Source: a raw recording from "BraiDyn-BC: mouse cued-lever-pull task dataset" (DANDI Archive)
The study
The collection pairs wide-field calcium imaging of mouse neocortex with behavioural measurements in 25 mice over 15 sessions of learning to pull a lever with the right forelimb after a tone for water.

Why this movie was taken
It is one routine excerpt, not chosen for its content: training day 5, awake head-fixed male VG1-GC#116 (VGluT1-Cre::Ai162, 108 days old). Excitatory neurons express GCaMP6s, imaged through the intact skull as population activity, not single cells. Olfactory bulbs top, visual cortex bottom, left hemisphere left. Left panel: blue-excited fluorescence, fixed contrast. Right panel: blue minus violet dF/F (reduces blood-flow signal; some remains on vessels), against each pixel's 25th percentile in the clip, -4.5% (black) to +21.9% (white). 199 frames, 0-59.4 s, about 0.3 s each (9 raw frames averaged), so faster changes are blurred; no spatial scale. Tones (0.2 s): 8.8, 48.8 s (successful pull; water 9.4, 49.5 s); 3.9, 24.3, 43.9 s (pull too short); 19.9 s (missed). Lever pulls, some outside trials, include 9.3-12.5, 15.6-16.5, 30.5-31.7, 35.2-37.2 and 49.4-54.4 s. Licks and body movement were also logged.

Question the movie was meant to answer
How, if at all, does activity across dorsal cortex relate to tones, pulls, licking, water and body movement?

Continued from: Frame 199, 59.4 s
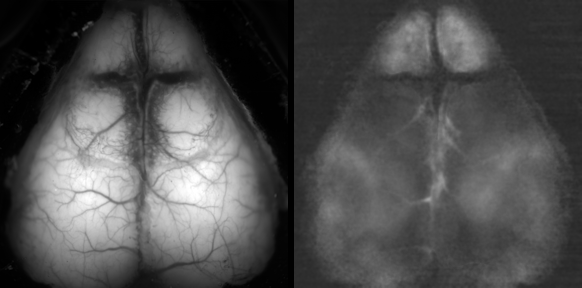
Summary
Excitatory cortical populations, reported by GCaMP6s, moved between a few largely bilateral states rather than staying silent until a cue. A limb/trunk-parietal state followed an untriggered pull and collapsed before any tone (0-2.1 s). After five of six tones left central cortex led within about 1 s, then right central or parietal cortex matched or overtook it; the 48.8 s tone lacked this lead. Each tone was answered with licking within 0.1-0.3 s, even in the missed trial. The two rewarded pulls recruited frontal, lateral and parietal cortex broadly, then narrowed to limb/trunk patches (11.7, 51.3 s). Lickless pulls gave weaker rises with no consistent side (15.6, 27.9, 30.5, 58.8 s), whereas the untriggered pull with licking developed a left bias and the strongest lateral activity (36.0-36.9 s). Between events, frontal-lateral activity (33.0, 39.6 s) and posterior, probably visual, bursts (6.6, 24.0, 41.4 s) appeared without a tone. The large sinus flares matched the seven lick bouts, so movement-linked blood volume or slight brain movement inflated those rises, while diffuse patches that outlasted them were probably neuronal.

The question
The movie answers this partly. Frontal activity tracked licking (correlation about 0.65-0.7 at a 0.6 s lag) somewhat better than pulling (0.4-0.5 at most 0.3 s lag); parietal activity tracked both about equally. Two-second body movement correlated with central and frontal cortex at about 0.75-0.8. Because licking, pulling and body movement overlap, these are not separate effects. Tones were followed by widespread activity in rewarded, too-short and missed trials, so success and pulling are unnecessary, but sound cannot be separated from the licking it prompts. The left lead came with six of seven lick bouts, one of them without a tone (36.0 s), and was absent from most lickless pulls, so it is not a simple sign of right-forelimb use. In sessions from training days 3 and 9 of the same mouse, the left-right difference during lick bouts varied in sign, so the pattern is not established. No distinct water response emerged: licking began before water, and only two trials were rewarded. Tones are not required for broad rises (0.9, 36.0, 59.4 s), but those followed or accompanied pulls. In another lever-pull task, widefield activity before licks and paw movements was as predictive as that before pulls, and the behaviours were highly correlated (PMC9671502).

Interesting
First, right parietal activity often follows the left lead and can persist after licking and pulling stop (26.1-27.3, 45.6-46.8 s). It could reflect bracing by the left limbs or an internal sequence. I am fairly confident of the order in this clip, less of its cause or generality; tone-aligned averages over whole sessions with tracking of all limbs, plus passive tones, would test it.

Second, the olfactory bulbs rose within about 0.4-1.2 s after each of the seven lick bouts ended, and also with several lickless pulls, while they fell deeply during frontal-lateral episodes (32.4-34.2, 40.2, 57.3 s) and once with lateral cortex (47.4 s). Breathing that changes around licking and facial movement is a plausible link. My confidence is moderate for the timing and low for the cause: breathing alters oxygenation even without neural change (PMC6893036), the correction is imperfect, and the deepest dips reach the bottom of the scale. Recording respiration would help.

Third, posterior, probably visual, cortex burst three times without a logged tone, lick or pull at that moment, stronger on the right at 6.6 and 24.0 s and on the left at 41.4 s, while limb/trunk cortex was dark or low. The bursts were 17.4 s apart, perhaps by chance. Each coincided with a brain shift of under a tenth of a pixel, opposite in direction to that during licking and far too small to create the signal, so a small movement may accompany them. Saccades drive mouse visual cortex through visual and non-visual input (PMC9534749), so eye tracking, darkness and retinotopic mapping could separate eye movement, visual input and internal activity.

